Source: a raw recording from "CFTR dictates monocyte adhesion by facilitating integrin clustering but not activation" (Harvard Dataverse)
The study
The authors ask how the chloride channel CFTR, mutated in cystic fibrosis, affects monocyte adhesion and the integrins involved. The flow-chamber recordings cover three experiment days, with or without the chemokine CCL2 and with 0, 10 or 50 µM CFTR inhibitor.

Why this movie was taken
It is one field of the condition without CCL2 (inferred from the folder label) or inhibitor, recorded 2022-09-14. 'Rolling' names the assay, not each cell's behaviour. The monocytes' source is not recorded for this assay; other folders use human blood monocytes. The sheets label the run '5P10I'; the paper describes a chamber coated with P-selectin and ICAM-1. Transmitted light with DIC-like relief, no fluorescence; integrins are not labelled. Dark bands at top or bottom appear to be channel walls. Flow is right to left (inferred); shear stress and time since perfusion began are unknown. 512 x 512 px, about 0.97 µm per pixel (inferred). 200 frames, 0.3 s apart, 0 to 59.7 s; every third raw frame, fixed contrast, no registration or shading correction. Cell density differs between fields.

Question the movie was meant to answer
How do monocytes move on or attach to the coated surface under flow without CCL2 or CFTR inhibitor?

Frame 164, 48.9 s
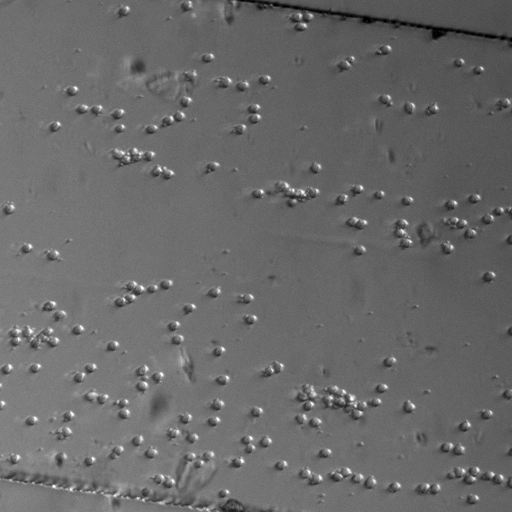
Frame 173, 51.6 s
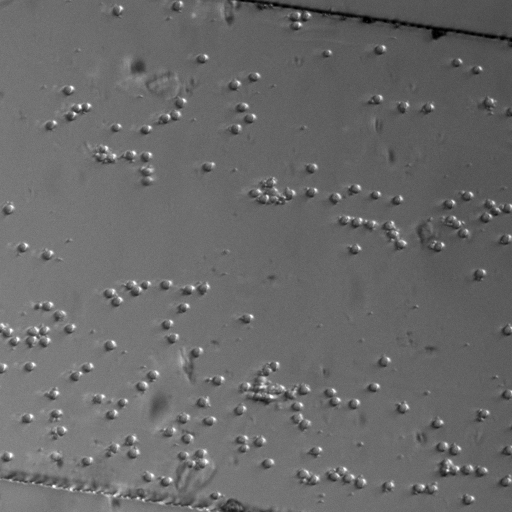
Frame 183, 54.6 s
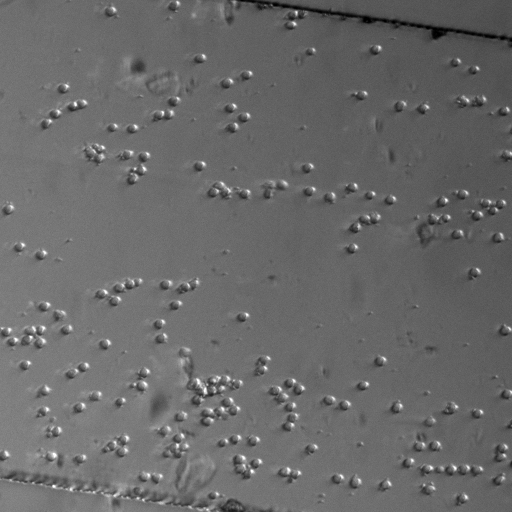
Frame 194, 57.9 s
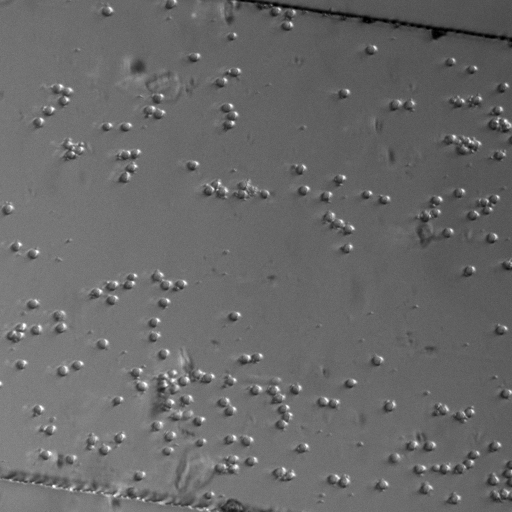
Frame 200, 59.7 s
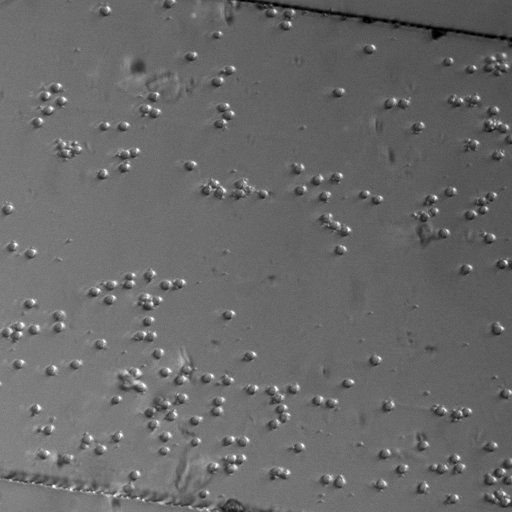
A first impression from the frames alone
The held monocyte seems to flatten after another cell collides with it, not steadily from the start. The frames show this cell keeping its position to within about 2 µm for the whole minute. It looks compact and smooth until about 46 s. A roller pushes against it and swings around it at 47.1–48.9 s. From about 51 s its relief looks lower and its outline rougher, and note 18 puts the relief loss at about 15% by 54.6 s. Force on bound β2 integrin is known to strengthen adhesion and drive spreading. My inference is that the push, or contact with the passing cell, triggered spreading. Slow spreading that only happened to become visible then is equally possible. This is one cell, without CCL2.

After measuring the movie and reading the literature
Held monocyte was flattening before the noted collision
One white blood cell held in place under flow was already slowly losing image relief, consistent with flattening, for over half a minute before the collision said to have set it off, although the loss sped up by some measures a few seconds afterwards.

The question is whether a monocyte held on the coated floor began to flatten because another cell ran into it. The decisive control, untouched held cells without CCL2 or inhibitor, could not be run: none was found in the movies opened. What can be tested is the timing in this one cell.

The event is real. The cell keeps its place to about 2 µm for the minute. A roller closes in from frame ~133, presses at about 150-157, swings over the top and is released by ~163.

The timing claim fails (1 of 1 cell). Relief fell from 43.8 to about 39.6 before this roller touched, at 3.0 %/10 s over frames 32-131 (1.6 by range); 40-59% of the loss up to frames 184-192 was then over. A frayed margin is visible by frames ~90-120. Just after release the cell lies on its earlier trend line. Sampling every third frame, one fixed contrast and one transmitted-light projection cannot create a slow trend in one cell while walls, specks and rollers stay level, but relief is not height.

Several results pull the other way. Range and peak brightness fall faster after 50-51 s, and SD slope roughly doubles after release, though its best single break is at 13 s. The cell was not untouched before: a small cell brushed past at 6-9 s and a tethered neighbour left by frame ~75. Conversely, a second neighbour 14-17 px away from frame ~172 and a slight, noisy dimming of nearby rollers could inflate the late drop.

With CCL2, 20 of 44 held cells lose >10% relief, including 4 of 10 with almost no passing contact; 2 of the 10 gain, and two of the 4 have close stationary neighbours. Cell (470,337), quite alone, loses 43%. Without CCL2, 2 of 7 held cells lose >10%, both touched by passers. Over 29 contacts on 21 cells, all with CCL2, slopes change no more than in untouched stretches (+0.5 %/10 s, CI -2.4 to +4.8). Changes of -8 %/10 s or more in range occur untouched in 13 of 44 cells, a count that picks extreme windows.

The best reading is gradual post-arrest flattening, not started by this collision. Whether contact hastens it without chemokine is untested, as are height, contact area and integrin. Gradual spreading after arrest is published (PMC11658764), and P-selectin with ICAM-1 under force activates β2 integrin within minutes (PMC9692129). The record mentions no such event; the paper could not be opened. Nothing new is established.

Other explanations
1. The noted collision starts the flattening (the reader's inference): about 2%. Against: 40-59% of the loss precedes it and there is no step.
2. Contact accelerates flattening already under way: about 10%. For: breaks at 50-51 s in two related measures, and an SD break at 13 s a few seconds after an earlier small cell passed. Against: the measures disagree on the break; 29 CCL2 events show no mean speed-up (wide interval). As large a change in range slope (-8 %/10 s or more) occurs in untouched stretches of 13 of 44 held cells, though that count takes each cell's most extreme window and so favours finding one.
3. Optical contamination from the second neighbour (14-17 px away from frame ~172) makes or enlarges the late drop: about 25% as a contributor. For: timing; the first neighbour altered the metrics from ~20 px. Against: the dimming crescent is on the far side.
4. Focus or lamp drift for the whole trend: under 3%. Against: fixed structures constant, near rollers +0.5 %/10 s before contact. For a local late effect: near rollers -2.1 %/10 s after contact, noisy.
5. Separation of the tethered neighbour (frames 1-75) explains the early texture loss: plausible then, but not the fall over frames 76-131.
Percentages for 3-5 are as contributors and overlap with the others.

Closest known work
PMC11658764 (opened at passages), the nearest: neutrophils on E-selectin + ICAM-1 + CXCL1 spread gradually over 10 min. Same: gradual post-arrest spreading. Differs: mouse neutrophils, chemokine, area/perimeter instead of relief, no collisions.
PMC9692129 (opened at passages): on P-selectin, with ICAM-1 enhancing it, force activates β2 integrin over the human neutrophil surface within minutes. Same: P-selectin/ICAM-1, no chemokine. Differs: integrin reporter, steady shear.
PMC5291781 (opened at passages): calcium burst in neutrophils on P-selectin ~75-100 s after arrest, requiring shear. Differs: calcium, no cell impact.
PMC6279920 (review, opened at passages): force on selectin/integrin bonds promotes arrest and spreading.
PMC13685610 (opened at passages): same group, actin cortex; no collision test in passages read.
Searches for collision-induced spreading returned no paper reporting it. Left as new: nothing established; only the untested possibility of contact-accelerated flattening.

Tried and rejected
Relief during frames 132-162 was set aside: the pressing neighbour raises it, then its passage drops it. High-pass 'roughness' falls early and gives no clear post-collision rise. The first per-event test (41 events, 29 cells, all CCL2; median change -1.5 against -0.5 %/10 s in untouched stretches, 21 of 41 negative) leaned weakly the other way but included one-frame events and outliers; it was redone per cell with longer events (SD +0.5, range +1.4 %/10 s, both intervals spanning zero). The main cell gave no automatic event because no clean window follows and was assessed with hand-set windows. Cells (102,336) and (143,386) were considered as held controls but one is displaced and the other arrives mid-movie, so this movie has no held control. A chemokine-free, uninhibited, never-touched held cell does not exist in the movies opened.

